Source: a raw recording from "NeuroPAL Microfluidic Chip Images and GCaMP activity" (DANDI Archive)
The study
The authors image activity throughout the head of C. elegans and identify neurons by the NeuroPAL colour code in a separate still image, to ask how the identified neurons represent chemical stimuli.

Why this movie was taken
It is one of many recordings of different worms, not chosen for what it shows. A young adult (20190928_03, strain OH16230) is semi-immobilized in a microfluidic chip and given 10 s pulses: 160 mM NaCl at 19.8-29.8 s, 2,3-pentanedione at 79.8-89.8 s and 2-butanone at 139.8-149.8 s. All neurons carry nuclear GCaMP6s; round spots are nuclei, brighter when calcium rises. Fine specks behind the brain are probably autofluorescent gut granules. One grey panel, spinning-disk confocal, maximum projection of 21 planes 1.5 µm apart, so nuclei at different depths can overlap. Four volumes a second, three averaged per frame (about 0.75 s); 240 frames, 0-179.2 s, cut from a longer recording. Pixels are 0.267 µm; the image is enlarged 2x. Fixed contrast, gamma 0.7, background already zero; no correction for motion or bleaching. The view may be rotated or mirrored. No colours or labels identify neurons here.

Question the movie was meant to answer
Does the brightness of any head nuclei change, which ones and when relative to each pulse, and do the three stimuli differ?

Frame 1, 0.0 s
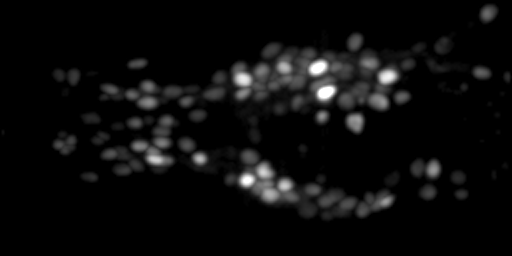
The animal's head nervous system is at rest, about 20 s before the first salt pulse. Each spot is a neuron's nucleus. The sparser nuclei toward one end are probably the anterior ganglion and anterior pharyngeal neurons near the nose. Behind them, two dense groups, probably ganglia around and behind the nerve ring, flank a dark core where pharyngeal muscle carries no neuronal label. The lower group trails into a thin string of nuclei, possibly ventral and retrovesicular ganglia.

Normally, ciliated amphid neurons sample chemicals at the nose and signal through the nerve ring to interneurons and then motor neurons. From other work, the ASE pair senses NaCl with opposite polarity: ASEL responds to increases, ASER to decreases. AWA and AWC sense attractive odours; AWC calcium falls with odour and rebounds on removal, so responses may come at pulse onset or offset.

Activity or expression already differs widely between cells. Two neighbouring nuclei in the upper ganglion are brightest, another few there and in the lower group are strong, and most are dim. One frame cannot separate high calcium from high GCaMP expression or overlapping nuclei, so this is only a baseline. Calcium in the nucleus also probably smooths fast events in the neurites.

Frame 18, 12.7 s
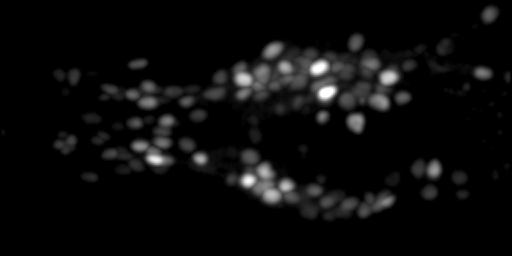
Before any salt arrives, a few neurons are already changing their calcium on their own, while most of the head stays steady. One neuron at the outer edge of the upper ganglion, dim at the start, brightens by about 4.5 s and keeps climbing to 12.7 s. This probably reflects sustained depolarization holding voltage-gated calcium channels open. Further toward the nose, one cell in the string of nuclei ahead of that ganglion behaves differently: it jumps between 2.2 and 4.5 s, then fades to near its starting level by about 10.5 s. A lower anterior cell on the opposite side of the head rises and falls with it, so the two probably share a drive that needs no added chemical. A small inner-edge neuron of the upper ganglion gives a separate pulse near 8 s. The fast rises and slower falls fit brief calcium entry followed by clearance and slow GCaMP6s unbinding.

These units thus act on separate schedules, perhaps driven by ongoing network activity or mechanical input from the chip. The two brightest nuclei sit at the top of the display range, so their apparent steadiness cannot rule out calcium changes. Responses to salt must be judged against this spontaneous activity.

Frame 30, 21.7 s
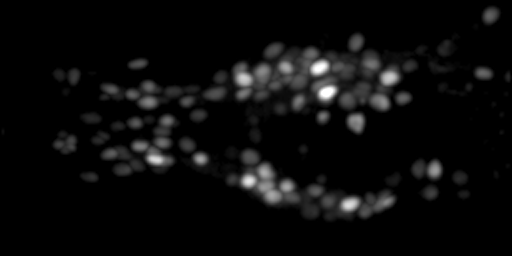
Just after the salt pulse starts, several neurons in different ganglia shift together, in both directions, but part of this shift was already under way. One neuron in the trailing string of the lower group climbs from about 15 s to roughly twice its resting level before salt arrives, then jumps between 20.2 and 21.7 s to become one of the brightest there. The outer-edge neuron that had stayed raised begins falling at the same time and has lost nearly half its signal before salt, so salt did not end its plateau. An inner-edge neuron is also rising by 17.2–18.7 s. What is new between 20.2 and 21.7 s is that dim anterior cells appear more clearly, another outer-edge neuron brightens modestly, and the rear cell of the lower front cluster dims while a cell beside it brightens.

Opposite changes in widely separated cells suggest a network switch, perhaps between motor states, with one group depolarizing while another is inhibited. Sensory input may have tipped a network already in transition; a single trial cannot exclude a spontaneous switch. Most nuclei stay steady, which argues against a global artefact, though the two brightest are at the display ceiling and cannot be judged.

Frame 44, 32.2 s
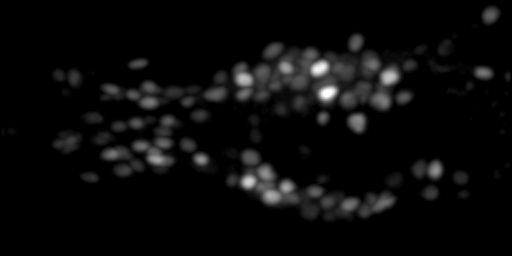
The salt-onset burst separates into two parts while salt is still present: the ganglion neurons report a passing event, but some anterior cells stay raised. The neuron in the trailing string peaks near 23.2 s, then fades through 27 s and is close to its neighbours' level by 32.2 s, probably as calcium entry stops and calcium is cleared. The inner-edge neuron of the upper ganglion holds until 23.2 s, then drops sharply by 25.5 s, and an outer-edge neuron fades more slowly from a peak near 24 s. In the lower group's front cluster, one cell brightens briefly by about 23.2 s while its neighbour falls to about half; both have largely reversed by 27–28.5 s. Such opposed activity suggests a short network switch, perhaps a fictive motor transition. Sensory adaptation is the alternative, but some participants were rising before salt.

Near the nose, by contrast, two or three neurons that rose with the pulse hold most of their gain to 32.2 s, which could reflect lasting salt drive or a local state. The brightest anterior neuron meanwhile loses about a third of its signal. No clear response follows salt removal by 32.2 s, though slight movement then could hide small ones.

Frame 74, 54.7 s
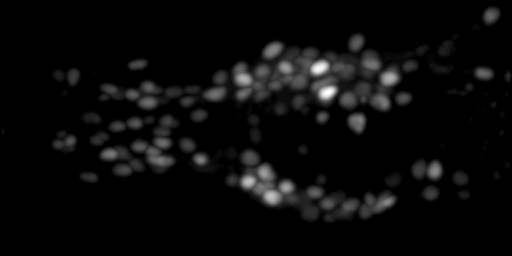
After salt is gone, the ganglia mostly return to quiet, and new activity moves to a few anterior neurons near the nose. One cell in the foremost cluster brightens from 36 to 39.7 s, then partly fades. A neuron just behind it climbs by 39.7 s, stands out sharply at 43.5 s, has lost most of that signal by 47.2 s and is near baseline by 54.7 s, fitting a brief calcium entry followed by clearance. A faint cell nearer the nose rises and falls over about the same period. These rises come roughly 6–14 s after salt removal, so a direct sensory OFF response is less likely than spontaneous or local circuit activity, perhaps pharyngeal. The anterior cells that rose with salt remain above their pre-salt level at 54.7 s, so their change outlasts the stimulus and cannot be a simple concentration readout. The once-brightest anterior neuron finishes its fall by about 40 s and stays low.

In the upper ganglion, an outer-edge neuron toward the front instead brightens gradually through 54.7 s, probably from slow sustained depolarization, while the trailing-string neuron that jumped around salt onset dims further. Most other nuclei stay steady. The blurred foremost cluster at 32.2 s makes 36 s the safer baseline.

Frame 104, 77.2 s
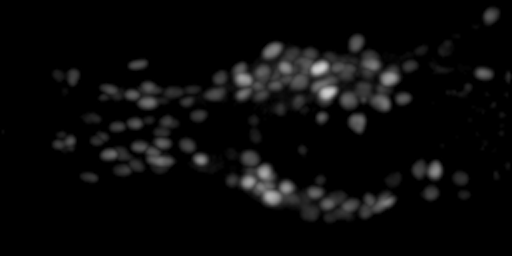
With no stimulus present, one neuron at the inner edge of the upper ganglion switches on and off by itself. It is dim through 62.2 s, clearly brighter at 66.0 and 69.7 s, mostly down by 73.5 s and near its starting level by 77.2 s. This fits a brief depolarized state that lets calcium in, then ends. It is the inner-edge neuron that was active around salt onset, and it had already pulsed near 8, 34 and 52 s, so it follows an irregular internal rhythm or motor state and does not need salt.

A neuron at the very front of that ganglion also flares alone near 62 s and fades by about 66 s. The two brightest nuclei do not fade smoothly: between about 55 and 59 s they drop together by roughly a sixth, and a bright cell at the ganglion's front dips with them, while most nuclei hold. Bleaching would not act so suddenly or selectively, so these neurons probably share a drive that weakens. The outer-edge neuron that had been climbing stays raised, consistent with slow, sustained depolarization.

Otherwise the head is quiet, giving a fairly stable baseline for pentanedione at 79.8 s.

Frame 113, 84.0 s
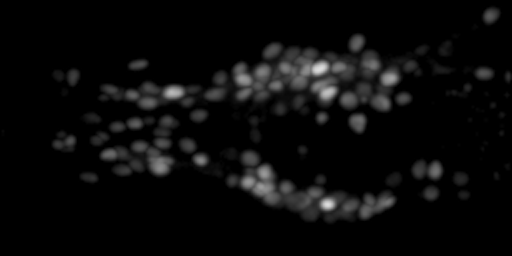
About 2 s after the pentanedione pulse begins, the network leaves its quiet state, and neurons in several ganglia switch in opposite directions. Little changes through 81.0 s. At 81.7-82.5 s, the bright rear cell of the lower group's front cluster starts dimming while a cell beside it rises. The cell in the string ahead of the upper ganglion and, more modestly, a lower anterior cell begin rising by 82.5 s, just before a trailing-string neuron, which brightens strongly by 84.0 s. Some upper-ganglion cells also brighten, while the outer-edge neuron loses its long plateau from about 81.7 s.

The rear lower-cluster cell dimmed at salt onset too, hinting at a shared downstream effect of stimulus delivery. The rising cells differ, however: this trailing-string neuron lies farther forward than the one that jumped around salt, which now stays dim, and the string and lower anterior pair did not rise with salt. Pentanedione thus recruits a largely different active group, perhaps a fictive reversal state. A flow change or chance spontaneous switch remains possible. The delay suits recruitment through interneurons, though odour arrival time and nuclear calcium also add lag. From other work, AWC-OFF senses pentanedione, but no dimming cell can be assigned to it here.

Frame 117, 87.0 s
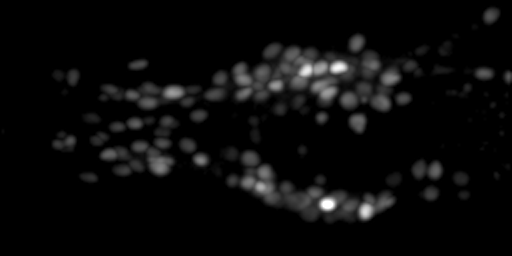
With pentanedione still present, the response spreads in a sequence. Two neurons flanking one of the brightest upper-ganglion nuclei switch on: the front one jumps by 84.7 s, and the rear one climbs steadily to become the brightest of the three by 87.0 s. Their shared rise probably reflects common input or electrical coupling. The trailing-string neuron becomes stronger still and stays high, while another farther back climbs mainly after 85.5 s, probably recruited later.

Meanwhile, the bright neuron between the flanking pair fades step by step and has lost about a third of its signal by 87.0 s. Its bright neighbour nearer the inner edge starts falling slightly earlier and loses a similar share, and some cells in the lower group's front cluster also fall. This fits reduced excitation or inhibition as calcium clears, because bleaching would not act this fast or selectively. These two neurons were therefore bright partly through steady calcium.

The flanking pair did not stand out during salt, hinting at an odour-related component, though one trial cannot prove it.

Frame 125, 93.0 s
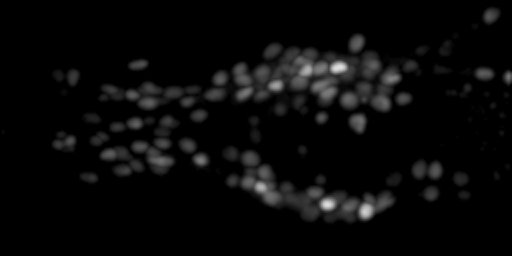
The network now leaves its pentanedione-associated state, and the cells that switched on shut down at different speeds. The neuron in the string ahead of the upper ganglion and the lower anterior cell, which rose together by 84.0 s, decline together too: both are still strong at 89.2 s, lose much of their signal by 90.7 s and are near their neighbours' level by 92.2-93.0 s. They probably share a common drive, which fails close to odour offset at 89.8 s, so calcium is cleared without replacement.

The trailing-string neuron stays intense until about 90 s before fading, and remains raised; the one farther back follows with a slight lag. Of the flanking upper-ganglion pair, the front neuron fades while the rear one stays bright, so any common input does not control both equally.

A lower front-cluster cell brightens modestly, perhaps released from inhibition. No strong new OFF response appears by 93.0 s. Ending near odour removal fits stimulus control, but spontaneous termination remains possible.

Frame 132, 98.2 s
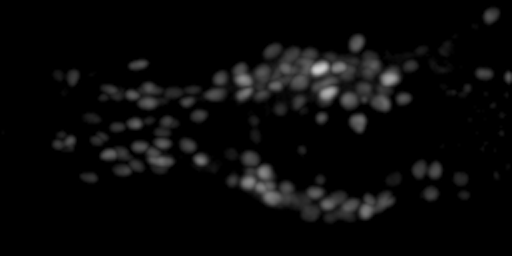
The network now swings back from its pentanedione-associated state, with opposed groups of neurons exchanging activity. In the upper ganglion, the rear flanking neuron and its front partner fade steadily from 93.0 s, while the neuron between them recovers, matching the rear one by about 96.0 s and becoming the brightest there by 98.2 s. Its bright neighbour nearer the inner edge and a cell at the rear of the ganglion brighten along with it. This mirrors the exchange after odour onset, so these are calcium changes and not bleaching or fixed expression.

The lower group does the same: the two trailing-string neurons fade, while several front-cluster cells rise as one bright cell among them dims. Calcium clearance probably explains the falls, and renewed excitation or release from inhibition the rises, perhaps a return to fictive forward drive. The recovery comes about 5–8 s after odour offset, late for a direct AWC rebound, though slow nuclear calcium or a spontaneous switch could also explain it.

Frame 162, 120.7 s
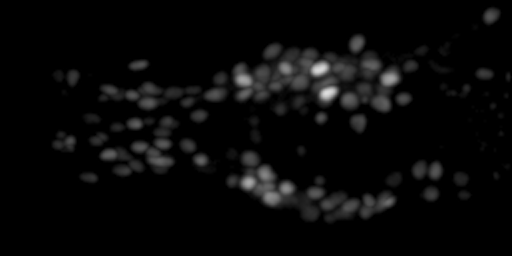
The head network finishes leaving its pentanedione-associated state and settles into a steady one, with the exchange mostly complete by about 105.7 s. In the upper ganglion, the bright neuron nearer the inner edge climbs sharply by 102.0 s and then stays high, while the rear flanking neuron fades to the level of its dim neighbours. Two cells farther forward in that ganglion also brighten and stay raised. In the lower group, one front-cluster cell rises through 105.7 s and holds, while the cell beside it fades by 102.0 s and a trailing-string neuron dims more slowly.

These neurons hold their new levels for about 15 s without a stimulus, so this looks like a self-sustaining network state, probably kept up by recurrent synaptic drive and tonic depolarization. It may be fictive forward drive, but no movement is measured here. A lasting odour after-effect is the alternative. This quiet state is the baseline against which butanone at 139.8 s can be judged.

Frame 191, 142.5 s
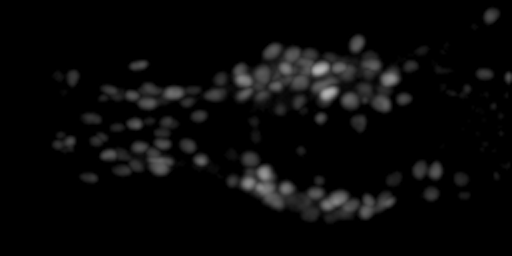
Less than 3 s into the butanone pulse, the network again leaves its steady state, and part of the pentanedione-onset pattern returns with almost the same delay. The cell in the string ahead of the upper ganglion and the lower anterior cell both start rising by about 141.8 s. An upper-ganglion cell near the outer edge also brightens, while the outer-edge neuron that had climbed slowly for over 20 s falls. In the lower group's front cluster, the bright rear cell dims while two cells beside it rise. One of these, at the rear margin, goes from near-dark to clearly visible and did not respond to pentanedione. The trailing-string cell that brightens now is also a neighbour of the one that led with pentanedione, which has not yet risen further. The two odours therefore recruit overlapping but not identical first responders.

The recurrence makes chance switching less likely for the shared cells, though fluid switching could still trigger them.

Before the pulse, the network was drifting: the main pentanedione trailing-string neuron had nearly doubled by about 131 s, and the rear flanking neuron crept up. An inner-edge upper-ganglion neuron rose by 135–138.7 s and was already falling by 141 s, so its rise was not butanone-evoked. The flanking pair shows no strong joint rise yet, but at 142.5 s it is too early to call this an odour difference.

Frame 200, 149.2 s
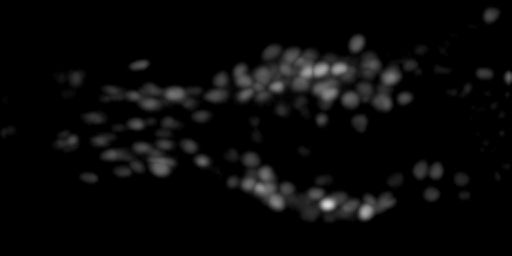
With butanone still present, the network repeats the later stage of its pentanedione response, more slowly, although the first cells to respond had done so just as fast. The trailing-string neuron that led with pentanedione rises gently through 145.5 s, then jumps by 147.0 s to become the brightest cell in the head, while its immediate neighbour fades. Another farther back climbs mainly from 147.0 to 149.2 s, again recruited later. The flanking upper-ganglion pair also switches on, the front cell by 147.0-148.5 s and the rear one close behind, some 7-9 s after onset against about 5 s for pentanedione.

Both odours thus reach the same later group, which probably belongs to a common command or motor state, with early input converging on it at different speeds.

The opposing group falls as before: the bright inner-edge upper neuron and several lower front-cluster cells dim as calcium clears, through lost excitation or inhibition. The neuron between the pair falls little so far, unlike during pentanedione. Slight movement blur at 147.0 and 149.2 s cannot explain such selective, opposed changes.

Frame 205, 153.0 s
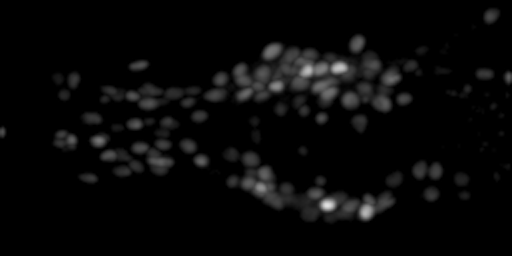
Butanone's removal at 149.8 s separates two activities: a short-lived one ends with the odour, while the wider network state continues. The neuron in the string ahead of the upper ganglion and the lower anterior cell fade together from about 150 s and are near their neighbours' level by 152.2–153.0 s. Their fall after pentanedione had almost the same timing, so both probably lose a stimulus-linked drive, whether odour or flow, and calcium is cleared. The cell at the rear margin of the lower front cluster, which came on with butanone and not with pentanedione, fades on the same schedule, so it is a candidate for a butanone-preferring response.

Both trailing-string neurons stay intense, probably held by recurrent excitation. In the upper ganglion, the rear flanking neuron climbs to become brightest there while the neuron between the pair now dims, so this opposition also repeats, only later than with pentanedione.

An outer-edge neuron toward the front of that ganglion brightens from about 150.7 s, which could be an OFF response or release from inhibition. An anterior cell near the nose also brightens strongly by 152.2 s, but it had already begun rising at about 147–148 s, before odour removal, so it is not a simple OFF response.

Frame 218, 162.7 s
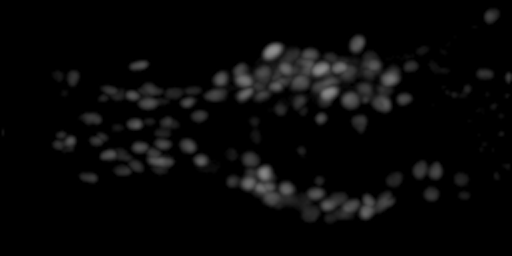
The network ends its butanone-associated state in two stages: the active neurons run down first, then the opposing group switches back on. Both trailing-string neurons fade gradually from 153.0 s and are near their neighbours' level by 161.2-162.7 s. In the flanking upper-ganglion pair, the front cell fades ahead of the rear one. This fits waning drive with calcium being cleared. Between 161.2 and 162.7 s the neuron between the pair, its inner-edge neighbour and two lower front-cluster cells brighten together, one of the latter having begun rising by about 159.7 s. Release from inhibition is a likely cause, perhaps with a return to fictive forward drive.

The same exchange followed pentanedione, but here it comes about 11 s after odour offset instead of 4-8 s. The state also began later, however. The trailing-string and flanking neurons were more than half on for about 9–11 s with pentanedione and 10–13 s with butanone, close to the 10 s pulse each time. The state could therefore be a delayed echo of the pulse passed through slow interneurons, or have a length set within the network; equal pulses cannot separate these.

The anterior cell near the nose fades by 159.7 s, while the outer-edge neuron keeps climbing, so they do not share one time course.

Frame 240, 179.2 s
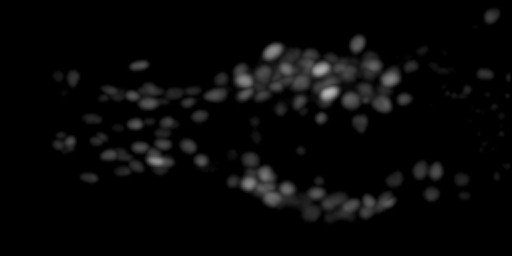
The head network settles back into the steady state it held before butanone, and most of the exchange is over within about 5 s. The upper-ganglion neuron between the flanking pair and its inner-edge neighbour climb to high calcium by 165.7–168.0 s, then largely hold to the end, while the rear flanking neuron falls to its dim neighbours' level by 168.0 s. The trailing-string neurons lose their remaining signal more slowly. The same pattern followed pentanedione, so it is probably a stable, recurrently maintained state, perhaps fictive forward drive, to which the network returns after either odour.

Some cells keep their own timing. The frontmost upper-ganglion cell fades through about 174 s, and a small inner-edge neuron dips by 168.0 s and recovers by 174.0 s, continuing its irregular pulsing. One anterior neuron, the one that was brightest there before it faded around salt, brightens again from about 165 s, nearly doubling by 179.2 s; this is too late for a direct OFF response and probably comes from local or pharyngeal activity. The outer-edge neuron stops climbing but stays high to the end, so its rise after butanone becomes a sustained plateau like the one it held before pentanedione.

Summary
The worm's head network links chemosensory neurons, through interneurons, to motor neurons; nuclear GCaMP6s reports each neuron's calcium with some lag. It started mostly steady, with a few neurons active spontaneously; one trailing-string neuron was already rising and an outer-edge upper-ganglion neuron already falling about 5 s before salt. Within 2 s of the salt pulse (by 21.7 s) the trailing-string neuron jumped, other cells joined, and part of the lower cluster dimmed briefly; the ganglia quietened by about 27–32 s, but some anterior cells stayed raised past 54 s. Pentanedione triggered a wider switch from 81.7–84 s: other trailing-string neurons and a flanking upper-ganglion pair rose by 87 s, while the two bright neurons and some lower-cluster cells fell. The reverse exchange came at about 94–98 s and settled by 106 s. Butanone evoked early changes by 142.5 s, but the full switch waited until 147–149 s and reversed from about 161 s. The network then settled near its earlier state. These opposed groups are probably fictive reversal and forward states, but no behaviour was measured.

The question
Partly answered. Some head nuclei clearly change with the pulses. Both odours raise two trailing-string neurons, the flanking pair, the cell ahead of the upper ganglion and a lower anterior cell, and lower the two bright upper neurons (87.0, 93.0 and 149.2–153.0 s against 54.7, 142.5 and 179.2 s). Salt recruits a largely different set: another trailing-string neuron, outer-edge cells and several anterior cells, some outlasting the pulse. The two brightest nuclei were at the display ceiling then, so small salt effects on them cannot be excluded. The odours share their first responders' timing (about 2–3 s) but differ in the later group's half-rise, about 4–6 s for pentanedione and 6–9 s for butanone. One lower front-cluster cell rose only with butanone (141.8–152 s), and early trailing-string recruitment differed too. In four other worms given these chemicals, many cells also changed abruptly within 5 s of 9 of 12 pulse onsets, but also at times without a pulse. With one pulse each, no buffer control and no identities, stimulus specificity remains unproven; in other work, sensory and command clusters responded weakly even to buffer-to-buffer switches (PMC13661047).

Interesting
1. The odour-associated state looks like a delayed copy of the pulse: its neurons were more than half on for about 9–13 s, and their on-delays and off-delays were similar, both longer for butanone. Slow transmission through interneurons and an internally set duration would both fit. Confidence is low, from two equal pulses. Varying pulse length and repeating trials would separate them.

2. An outer-edge upper-ganglion neuron climbed slowly and then fell within about 2–3 s of both odour onsets; it is high at 54.7 and 179.2 s and low at 93.0 s. Its first fall began at about 15 s, before salt, so resets can also be spontaneous. It may integrate time in one state and be reset by inhibition. Confidence is moderate for the pattern, low for the mechanism. NeuroPAL identification, longer stimulus-free recordings and silencing it would help.

3. The cell ahead of the upper ganglion and the lower anterior cell rose about 2–3 s after both odour onsets and lost half their signal about 1 s after both offsets, while other neurons outlasted them. They may follow odour or flow, yet neither rose with salt, and both rose together at 3–6 s without any pulse. Confidence is high for timing, low for cause. Buffer-to-buffer switches and synaptic-release mutants would separate flow, sensory and network drive.

